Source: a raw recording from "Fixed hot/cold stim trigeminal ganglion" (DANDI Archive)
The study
Larval zebrafish are imaged while flowing water is warmed and cooled in a fixed sequence, to ask how neurons of the trigeminal ganglion (head somatosensory neurons) respond; the study description also names the lateral hypothalamus.

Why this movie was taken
It is one of several planes recorded in each fish, each with its own run, and was not chosen for what it shows. Fish 42, 5 days post fertilisation, nac -/-; Elavl3-H2B:GCaMP6s (neuronal nuclei, brighter as calcium rises); the file name's 'vglut' may mean a second label. Single plane (index 4) aimed at the trigeminal ganglion; neighbouring brain and ganglia may be included, and no structure is labelled. One panel, 0-1073 s, 198 frames, 13 raw frames (5.4 s) averaged per frame, so fast events blur. Pixels 0.434 µm; fixed contrast, gamma 0.75; no motion or bleaching correction. Sideways or depth shifts can mimic activity. Water (°C): 24.5 at 0 s, 18.7 at 78, 25.0 at 105, 23.9 at 136, 30.6 at 164-175, 28.6 at 195, 33.7 at 226, about 32 at 257-301, 31.1 at 323, 18.4 at 414, 18.0 at 498, 25.0 at 543, 25.2 at 626, 32.5 at 666, 31.4 at 744, 25.2 at 807, 24.1 at 868, about 18 at 926-971, 28.7 at 1007, 25.2 at 1052, 31.9 at 1073.

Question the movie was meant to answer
Does fluorescence of nuclei in this plane change with water temperature, and if so where and when?

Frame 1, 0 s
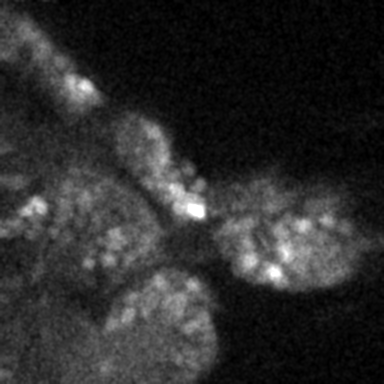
Trigeminal sensory neurons carry touch, temperature and irritant signals from the larval head skin into the hindbrain. Their peripheral endings lie in the epidermis. In zebrafish, Trpv1 is described as a heat receptor; Trpa1b mainly detects irritants, and its loss spares sensory-neuron responses to noxious heat (PMC12633415). If warmed or cooled water depolarises these endings, the cells fire, calcium enters and spreads to the nucleus, and the nuclear GCaMP6s brightens. The signal decays over about 4 s (PMC8154985), so this recording is suited to sustained responses and bursts rather than individual spikes. The changing water temperature will test whether cells prefer warmth, cold or the change itself; steady flow also gives a mechanical input.

At the start, in 24.5 °C water, several compact groups of neurons are separated by dark, unlabelled tissue. The narrow chain of nuclei, with a few rounded cells budding from its edge, and the neighbouring oval cluster are both candidates for cranial ganglia, either of which might be the trigeminal; the other rounded masses could be brain lobes. Baseline is uneven: one cell at the chain's tip is saturated, and scattered nuclei in the oval cluster are bright while most are dim. That could reflect ongoing activity, higher indicator expression or a second label, so only later change can reveal a response.

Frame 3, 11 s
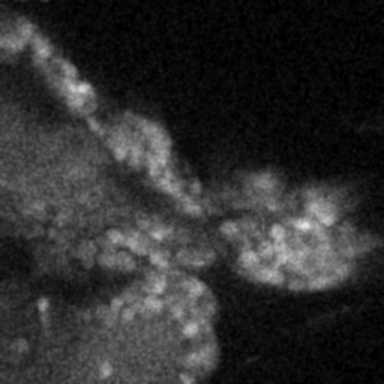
The ganglia and brain have probably shifted in depth relative to the imaging plane, so this interval shows different cell layers rather than a clear calcium response. Across 11 s, the deep tissue beside the chain loses its domed outline and a band of previously unseen nuclei fills the gap to the rounded lobe. A thin strand now nearly bridges the chain's two cell groups. Calcium can dim or brighten a nucleus, but it cannot rearrange tissue like this, and the state at 5 s is intermediate, fitting a progressive drift. Settling of the preparation or stage at the start of the run, or slow movement of the larva, could each cause it.

The saturated cell at the chain's tip fades by 5 s and is no longer distinct at 11 s. Its calcium may have fallen, but it may equally have left the plane. The recorded cooling reaches 18.7 °C only at 78 s, so a thermal cause is unsupported. The 0 s image is therefore a poor baseline for judging later responses.

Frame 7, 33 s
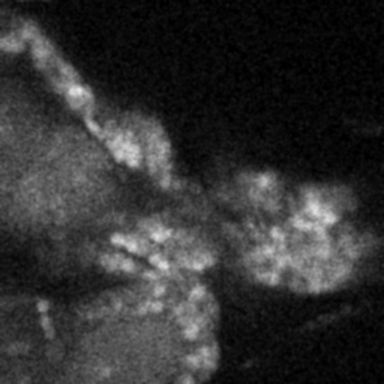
The tissue is still drifting through the imaging plane, more slowly than in the first 11 s, and this accounts for most of the change better than calcium does. The chain's tail of nuclei fades stepwise from 16 s and is almost gone by 33 s. Nuclei along the lower margin of the deep tissue also disappear, leaving smooth, diffuse signal that is probably neuropil or out-of-focus cells. Over the same period, the band of nuclei above the rounded lobe sharpens and a dark cleft opens between its rows. Gains and losses in neighbouring structures at the same pace suggest an exchange of cell layers.

One group of neurons on the inner side of the chain brightens gradually, becoming clearly brighter than the outer cells beside it. The water may already be cooling toward 18.7 °C at 78 s, so a cold response is possible. However, the group's shape changes as it brightens, so new nuclei entering focus remain the likelier cause.

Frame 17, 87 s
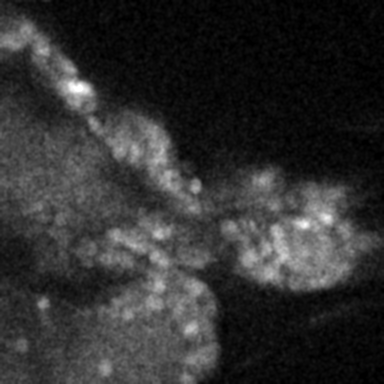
One neuron, or a tight pair, in the narrow part of the chain is the best candidate so far for a cooling response. It brightens from about 60 s to near saturation by 71-76 s, as the water approaches 18.7 °C, while the adjacent chain changes little. Calcium entry during sustained firing would fit, but slow focal drift could still contribute, and only a repeat in later cooling would settle it.

The inner chain group instead dims gradually after about 49 s, which weakens the possible cold response noted earlier.

Between 76 and 87 s the tissue shifts depth again, faster than before. The chain's tail and nuclei along the deep tissue's lower margin return, while the band above the rounded lobe loses its crisp rows. This partial reversal argues against simple one-way settling; larval movement or thermal shift of the mount are possible causes. The two sharp bright nuclei in the oval cluster at 87 s appear with this shift, so they are not clear responses.

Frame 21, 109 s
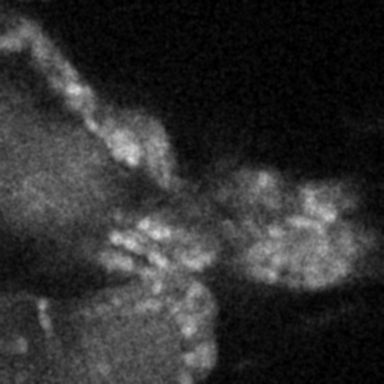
One nucleus at the outer edge of the band above the rounded lobe brightens as the water rewarms from 18.7 °C at 78 s toward 25.0 °C at 105 s. Barely distinct at 87 s, it is the brightest cell in the band at 98-103 s and only slightly dimmer at 109 s. Its neighbours gain less and mostly later, so calcium entry during rewarming is plausible, although refocusing may contribute.

The tissue moves back through the plane over the same period. The round cell budding from the chain fades stepwise and is lost by 103 s, the chain's tail shortens, and the band's rows become crisp again, much as at 33 s. A shift that came with cold and reverses with warming favours thermal movement of the mount or optics over random larval movement, though one cycle is thin evidence. Temperature-locked brightness could therefore be an artefact. The inner chain group brightens at 103-109 s; because it was also bright in a similar layer at 33 s, refocusing explains this better than a warm response.

The candidate cold-responsive neuron in the narrow chain dims steadily after 87 s. Calcium clearance as cold-driven firing stops would fit, with nuclear GCaMP6s lagging, but the neuron may also be leaving focus, so the case remains unproven.

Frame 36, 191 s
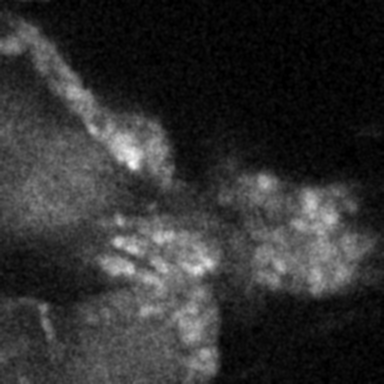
Two neighbouring cells in the thin strand of nuclei beside the rounded lobe give the clearest heat-linked signal so far, in two separate bursts. Both are dim through 158 s. The lower one is very bright at 163 s, as the water nears 30.6 °C, and back to baseline at 169 s. Both are then saturated at 174-180 s and dim again by 185 s. The surrounding layer hardly changes, so drift in depth is a poor explanation and calcium entry during firing is likelier. The interruption while the water holds near 30.6 °C shows intermittent bursts rather than a smooth rise followed by adaptation. The final fall, from saturation to baseline in one 5.4 s step, is faster than the 3.5-4.1 s decay reported for this reporter would give (PMC8154985); warm water may speed clearance, but a small sideways shift at 185 s means brief displacement is not excluded. If the strand lies in brain rather than ganglion, a heat signal probably reaches it through synapses.

The layers exchanged mainly by 120 s, then changed little during this larger warming. That weakens the earlier idea that temperature itself moves the tissue. The candidate cold-responsive neuron does not re-brighten with heat, but its dimming remains ambiguous.

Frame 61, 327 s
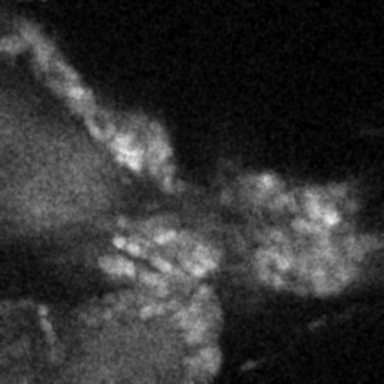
Two neurons in the oval cluster fire brief bursts as the water warms from 28.6 °C at 195 s to 33.7 °C at 226 s. Both stand out at 212-218 s among neighbours that change little, and a third cell at the cluster's inner edge joins them at 218 s, which favours calcium entry over drift. All are dim at 223-229 s, in the hottest water, yet the central one flares again alone at 234 s and is dim by 240 s. Such interruptions fit short bursts in hot water better than a signal tracking temperature or adapting smoothly. Heat-activated cells make this cluster a plausible trigeminal ganglion, though activity alone cannot identify it.

Another neuron in the cluster's upper group brightens gradually from about 261 s and stays bright. It could be tracking sustained warmth, but slow drift may contribute. In the upper group nearer the chain, one cell rises modestly at 316-321 s in steady water near 31-32 °C, probably firing without a thermal trigger.

The two strand neurons show no comparable flare at 212-234 s, which weakens their case as reliable heat responders.

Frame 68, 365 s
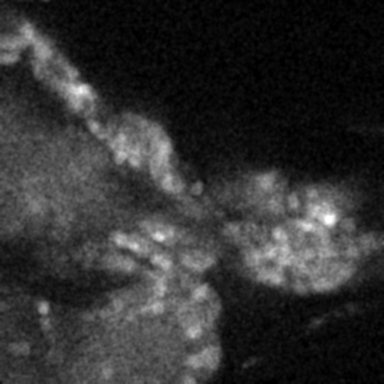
The tissue is again exchanging cell layers, probably as the water cools from 31.1 °C at 323 s toward 18.4 °C at 414 s. Little moves until about 349 s. By 365 s the small round cell beyond the chain's tail has reappeared, the tail is fuller, and the oval cluster has gained nuclei on its inner side, while the band above the rounded lobe loses its outer cells. This resembles the shift at 76-87 s. The same exchange occurs at the same point of the water programme in three other planes of this fish, recorded in separate runs, so thermal movement of the mount or optics is likelier than random larval movement. Heating without much movement shows that the link is not simple. The inner chain group's dimming fits this refocusing.

The narrow chain's candidate cold-responsive site brightens moderately. That could be a repeat response, but its outline changes with the shift and the same cell cannot be confirmed.

The oval cluster's persistently bright upper neuron becomes brighter and sharper rather than fading, which weakens the idea that it tracks sustained warmth, though refocusing may contribute.

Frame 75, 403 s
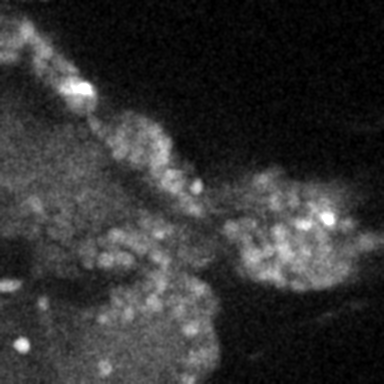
The narrow chain's candidate cold-responsive neurons repeat their response as the water cools toward 18.4 °C at 414 s. The site rises modestly until 381 s, then climbs to saturation by about 392-398 s and spreads across what look like two adjoining cells by 403 s. Chain cells farther from the tail change much less, so calcium entry during sustained cold-driven firing is now a stronger reading. During the first cooling the site also brightened mostly before the tissue shifted. Drift adds to the rise: the chain's tail keeps filling in and the small round cell beyond it brightens.

A round cell in the deep tissue beside the rounded lobe goes from barely visible at 381 s to near saturation at 403 s. An elongated cell nearby, in the dark gap, appears over the same period, so both may be entering focus, although cold activation of the round cell is possible. One nucleus in the upper margin of the rounded lobe brightens modestly at 403 s while its neighbours hold. One nucleus in the band above the lobe brightens at 376-387 s and fades by 392 s, perhaps a brief burst.

The oval cluster's persistently bright upper neuron stays bright through cooling, further weakening the warmth-tracking idea.

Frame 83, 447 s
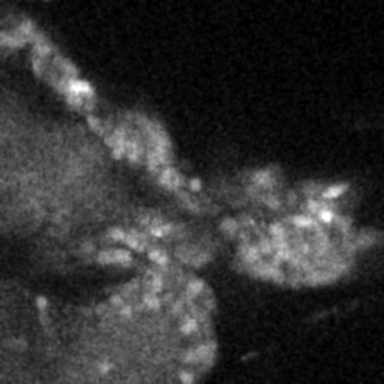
The candidate cold-responsive neurons in the narrow chain probably fire less strongly while the water stays near 18 °C. They remain saturated past 419 s, then dim, and by 447 s the bright area has shrunk though it still exceeds the neighbouring chain. That fits a response strongest during cooling with a weaker sustained component. Part of the fall is refocusing: the chain's tail and the small round cell beyond it fade over the same period, so layers keep moving although the water is steady.

Two adjoining nuclei in the band above the rounded lobe flare together at 414-419 s, just as cooling ends. They dim by 425 s, lift again at 430-436 s and then subside, while their neighbours stay in place. Repeated shared firing is likely, but its link to cold is unclear.

Above the oval cluster, an elongated cell is clear from 425 s, perhaps entering focus. Its jump to saturation at 436-441 s and partial fall by 447 s suggest added calcium. The deep round cell dims abruptly by 425 s and is nearly lost by 447 s, so it remains ambiguous.

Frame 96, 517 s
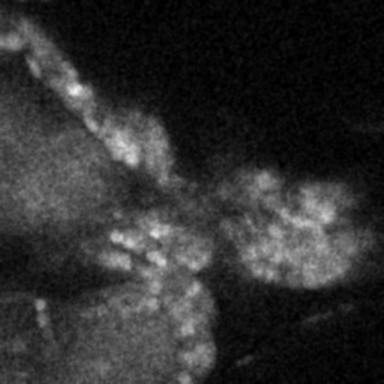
Neurons in two separate small groups above the oval cluster probably fire a shared burst during steady cold. At 468 s one cell beside the persistently bright upper neuron saturates and a pair in the other group brightens; the pair peaks at 474 s and both fade by 479 s. At 490 s another cell in that second group flares on its own. Most neighbours hold position, favouring calcium over drift. A nucleus in the rounded lobe's upper margin also bursts alone, bright at 452-458 s and fading by 463 s. With the water near 18 °C, temperature change is an unlikely trigger; spontaneous activity, flow or movement could be responsible. The elongated cell is gone by 458 s, so its earlier flare cannot be followed.

The narrow chain's cold-responsive site shrinks to one small bright spot by 468 s, brightens again at 479-490 s, and is still above its neighbours at 517 s. This supports continued, fluctuating cold-driven firing rather than a smooth decline, though early rewarming may now contribute.

The small round cell beyond the tail is lost by about 479 s, while the inner chain group brightens, as at 33 and 109 s, so refocusing is likely. Because this return begins in steady cold, the tissue seems to relax after the temperature stops changing rather than to follow temperature itself. The persistent upper neuron's dimming is similarly ambiguous.

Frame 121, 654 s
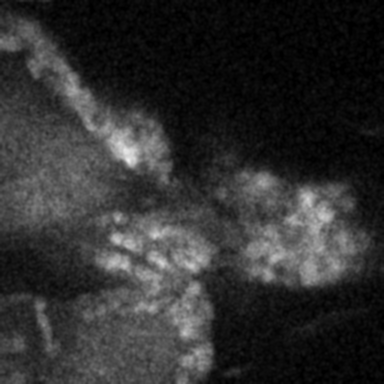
One nucleus in the band above the rounded lobe fires again as the water rewarms. It is bright at 528 s, with the water near 23 °C, stays raised to 539 s and fades by about 550 s. It appears to be the same outer nucleus that brightened at 98-109 s, during the first rewarming from about 18 °C, and it stands out more clearly from its neighbours this time. A repeat at the same stage favours rewarming-driven calcium entry over a chance burst or refocusing.

The narrow chain's candidate cold-responsive neurons probably stop their residual firing. The last bright spot, still clear at 517 s, has largely gone by 523 s and is at its neighbours' level by 534 s, before the water reaches 25.0 °C at 543 s. Nuclear calcium clearing after cold drive ends would fit, but the chain's tail shortens and strands between the oval cluster's groups disappear over the same step, so refocusing may contribute.

The tissue then holds much the same layer through the 25 °C plateau, with only small fluctuations, giving a better baseline. By 654 s, with the water near 31 °C, neither the strand pair nor the oval cluster's earlier heat-responsive sites flares. This further weakens the strand pair's case, although the peak is still ahead.

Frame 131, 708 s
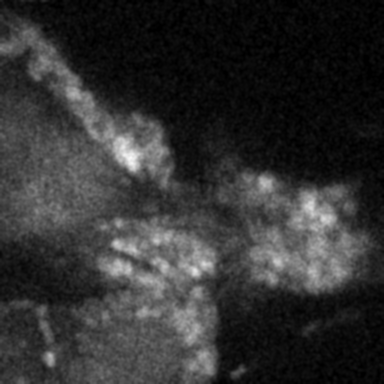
Two neurons in the oval cluster repeat their bursts in hot water, one central and one near the lower inner edge, apparently the same sites that responded at 212-218 s. Both rise a little at 659 s, are near baseline at 665 s, very bright at 670-675 s, just after the water reaches 32.5 °C, and dim again by 681 s. At 703 s, with the water steady near 32 °C, the central one saturates again for a single frame while the inner site and a third cell in the cluster brighten less; all are dim at 708 s. A small focus change at 670 s softens some neighbours, but it would not single out these sites repeatedly, so calcium entry during firing is likelier. The burst on the plateau means they do not simply signal warming or adapt to silence; they seem to fire intermittently in water near or above 32 °C. This strengthens the cluster's case as trigeminal ganglion without proving it.

The strand pair beside the rounded lobe stays dim throughout. A third cell, at the strand's far end and separate from the pair, brightens at 692 s, dims at 697 s and is bright again at 703-708 s. This is probably intermittent firing in hot water or spontaneous activity; it is not a late response of the earlier pair.

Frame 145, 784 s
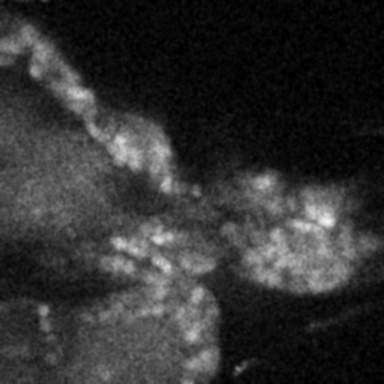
The tissue begins another exchange of cell layers, probably as the water cools from 31.4 °C at 744 s toward 25.2 °C at 807 s. It holds its layer through the warm plateau until about 757 s. By 773-784 s the chain's tail fills in, the small round cell beyond it returns, the oval cluster gains inner-edge nuclei and the band above the rounded lobe loses outer cells. This third match to cooling, now well above 18 °C, strengthens the case for thermal movement of the mount or optics, tied to cooling itself rather than to cold. Modest brightening in the narrow chain and in the upper group farther from the chain therefore cannot be called a cooling response.

Before this, one neuron in the upper group nearer the chain saturates at 724 s, stays bright to 735 s and is nearly dim by 741-746 s while its neighbours hold position. It probably fires without a thermal trigger, since this site also brightened in steady warmth near 321 s and in steady cold at 490 s. The third strand cell dims by 719 s and recovers at 730 s, so its signal fluctuates; the heat-linked pair stays dim. The oval cluster's two sites do not flare clearly again as the water begins to cool below about 32 °C.

The band nucleus that fired on rewarming flickers for one frame at 773 s, during cooling, so warming may not be its only trigger.

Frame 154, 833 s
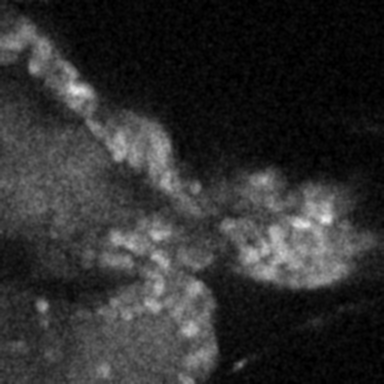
One neuron in the outer part of the band above the rounded lobe probably fires a brief burst near the end of cooling. It saturates at 801 s and is back to its neighbours' level by 806 s, while adjacent nuclei hold position, so drift cannot easily explain it. The fall is quick for nuclear GCaMP6s, which suggests very brief firing. One isolated event as the water nears 25.2 °C cannot show cold sensitivity.

The tissue continues changing layers after 807 s, when most of the cooling is over. By 817-833 s a strand extends beyond the chain's tail, the oval cluster's inner nuclei sharpen, and the inner chain group dims. The same delay appears in neighbouring planes of this fish, so the mount or preparation probably lags the water rather than drifting independently.

The narrow chain's candidate cold-responsive site stays only moderately bright, well below its saturation near 18 °C although a comparably deep layer is now in view. Refocusing alone can account for this modest signal, and its weakness fits a need for colder water. Refocusing could also explain the brightening of one nucleus along the oval cluster's upper edge.

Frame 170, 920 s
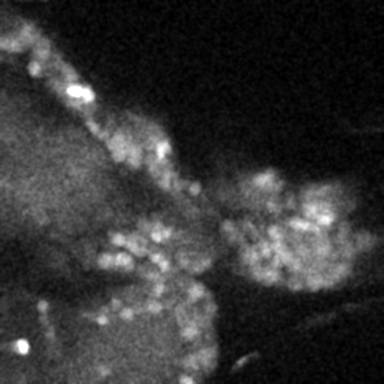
The narrow chain's candidate cold-responsive neurons fire again as the water cools from 24.1 °C at 868 s toward about 18 °C at 926 s. This is their third brightening in three coolings to about 18 °C. The site is moderate through 877 s, brighter by 893-904 s and saturated across two adjoining cells at 920 s. At 833 s, with a comparable layer in view, it was only moderate, so focus alone is a poor explanation and cold-driven calcium entry is now the best reading.

The round cell in the deep tissue beside the rounded lobe, apparently the one that flared at 403 s, is faint at 904 s and saturated by 915-920 s. A nucleus in the rounded lobe's upper margin also brightens at 920 s, apparently the one that rose at 403 s. These repeats strengthen the case for cold activation of both. One neuron in the chain's outer group also brightens by 920 s, as a single event so far.

Drift continues: the tail retracts and the small round cell fades by 861-877 s, then returns. The oval cluster shows no comparable flare.

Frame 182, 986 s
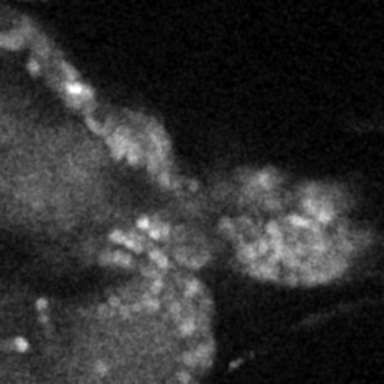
The cold-driven neurons keep firing, at different strengths, while the water is held near 18 °C. The narrow chain's cold-responsive pair is saturated at 931 s, falls by 942-953 s, then stays above its neighbours; by 986 s one cell is still very bright and its partner only moderate. This repeats the decline of the previous long cold period, supporting a strong response to cooling with a weaker sustained part, though the last drop includes early rewarming.

The round cell beside the rounded lobe stays saturated to 942 s and dims gradually to about 970 s while remaining in place, so falling calcium explains it better than loss of focus; it then brightens again by 986 s. The nucleus in the lobe's upper margin saturates at 926 s, fades by 937 s and flares again at 959-964 s, so it fires in repeated bursts. The chain's outer neuron peaks at 926-942 s and drops to its neighbours' level by 953 s: a real burst, but its cold link rests on one cooling here. Two adjoining cells in the oval cluster brighten at 953-959 s and fade by 964-970 s, a brief event in steady cold.

The outer band nucleus that fired at 98-109 and 528-539 s brightens again at 986 s, as rewarming starts, which favours a rewarming response. The small round cell beyond the tail fades gradually, suggesting slow drift.

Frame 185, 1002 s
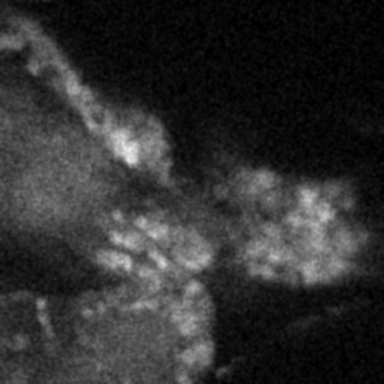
A nucleus in the band above the rounded lobe fires as the water rewarms from about 18 °C toward 28.7 °C at 1007 s. Bright at 986 s, it saturates at 991 s and sinks almost to its neighbours' level by 1002 s while adjacent nuclei stay recognisable. The same outer nucleus brightened during both earlier rewarmings from 18 °C, at 98-109 and 528-539 s, so a response to rewarming is now the best reading. It did not flare in the hottest water, which suggests sensitivity to the rise out of cold, or release from cold inhibition, rather than to heat itself; the single flicker at 773 s during cooling shows this is not absolute.

The narrow chain's cold-responsive neurons probably stop their residual firing. The brighter cell falls sharply by 991 s and reaches the surrounding chain's level by 997 s, before the largest tissue shift. This matches the loss of residual signal during the previous rewarming and strengthens the cold-response reading, though some drift is already under way.

The round cell beside the lobe is bright once more at 991 s, then nearly disappears by 1002 s, through falling calcium, focal shift or both. By 1002 s the chain's tail has shortened and the oval cluster has lost its inner-edge nuclei, so the inner chain group's brightening probably reflects refocusing, as at 109 s.

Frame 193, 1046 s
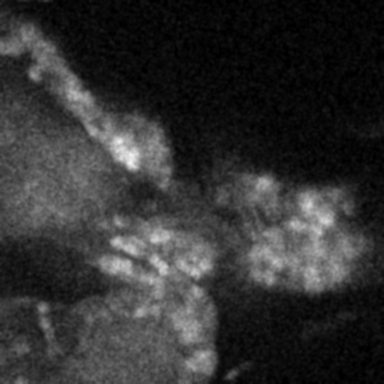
No neuron in this plane shows a clear flare as the water passes its 28.7 °C maximum at 1007 s and cools toward 25.2 °C at 1052 s. The oval cluster's two heat-responsive sites stay near their neighbours' level at 1008 and 1019 s, despite a warming of about 10 °C from the cold plateau and a focal layer close to that of the previous heating. They probably need hotter water, though their bursts are sparse enough that silence is weak evidence. In a neighbouring plane of this fish, cells at similar places in the cluster do brighten during this rewarming, so the cluster as a whole is not bound by one high threshold.

The narrow chain's cold-responsive neurons also remain quiet during this mild cooling, which fits a need for colder water.

The inner chain group stays bright and the band above the rounded lobe keeps its rows. Small losses along the lobe's upper margin and a slight downward displacement suggest only slow drift. The chain's tail does not refill by 1046 s, which fits tissue movement that lags the water.

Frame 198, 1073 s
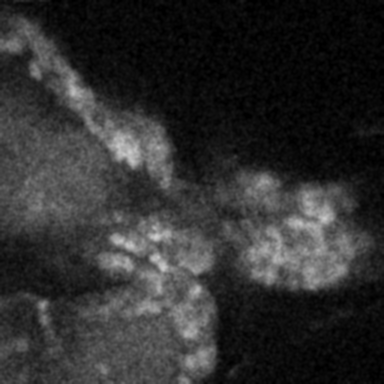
No clear heat response appears before the recording ends, although the water warms from 25.2 °C at 1052 s to 31.9 °C at 1073 s. The oval cluster's two heat-responsive sites stay near their neighbours' level, and the strand pair does not repeat its flare. During earlier heatings the oval sites fired mostly near or above 32 °C and only in brief bursts, so the recording may stop too soon; changed focus could also hide them.

The tissue instead exchanges layers. Between 1057 and 1062 s the band's outer group loses its distinct nuclei together, the oval cluster gains inner-edge signal and the chain's tail sharpens, while the inner chain group dims gradually. This resembles the earlier cooling-linked shifts but occurs as warming resumes, as expected if the mount lags the water.

Overall, the narrow chain's repeated cold response remains the best-supported thermal signal. The outer band nucleus, which fired on all three rewarmings from 18 °C, comes next, followed by the oval cluster's bursts in two heatings; drift limits all three.

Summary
Skin endings of head somatosensory neurons convert temperature into firing; calcium then reaches the nucleus and brightens GCaMP6s. Here most nuclei changed little with temperature, while a few flared against steady neighbours. Two adjoining cells in the narrow chain brightened as water cooled to about 18 °C (71-76, 392-419 and 915-931 s), weakened with fluctuations during both long cold holds, and lost their residual signal on rewarming. A round cell in deep tissue and a nucleus in the rounded lobe's upper margin brightened in both long coolings (403 and about 920 s). One outer band nucleus fired on all three rewarmings from 18 °C (98-109, 528-539 and 986-991 s). Two oval-cluster neurons fired brief bursts in water at about 32 °C or above (212-218, 659-675 and 703 s; one also at 234 s), with silent gaps between. Two strand cells flashed at 163-180 s near 30.6 °C and not again. Other cells burst without a consistent thermal link. Tissue layers repeatedly exchanged. This movement followed recent temperature change with a lag and recurred in three other planes of this fish, so it is probably thermal movement of the preparation or optics; many slower brightness changes reflect refocusing.

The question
Partly. Some nuclei do change with water temperature. The best evidence is the narrow chain's cold response: in water below 21 °C it was brighter than its focal layer predicts by about four times the scatter, and at 833 s, in a comparable layer but 24.7 °C water, it was not. It was also bright at 0 s in 24.5 °C water, but in a deep layer that explains this. The band nucleus on rewarming comes next, with one flicker during cooling (773 s) against it. The oval cluster's bursts in hot water recurred in two heatings, but were absent at 30.6 °C, at 28.7 °C and by 31.9 °C at the end. The deep round cell and lobe-margin nucleus are tentative. The movie cannot show that any of these cells belong to the trigeminal ganglion.

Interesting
1. In this plane the clearest cold and heat sites lie in separate structures, the chain and the oval cluster, but neighbouring planes of the same fish show cold-activated cells in the groups above the oval cluster as well as heat-activated cells within it. So the cluster probably mixes or layers both kinds. Confidence is moderate. Anatomical registration, a trigeminal marker and motion-corrected volumes would test it.

2. One band nucleus fired when water rose out of cold rather than in the hottest water. This could be sensitivity to warming from a cold-adapted state, or rebound as cold-driven inhibition ends, and if the band is brain, a computed signal. Confidence is moderate in the repeat, low in the cause. Steps to fixed temperatures from cold and warm starts, with inhibition blocked, would separate these.

3. The oval sites fired in short bursts with gaps of 5-30 s, even in steady water near 32 °C (703 s), sometimes together. Hot water may raise the chance of firing, or of struggling that stimulates the skin, rather than drive a graded response. Confidence is moderate in the bursts, low in any cause. Faster imaging with tail tracking, flow-off controls, and trpv1 mutants would test this.

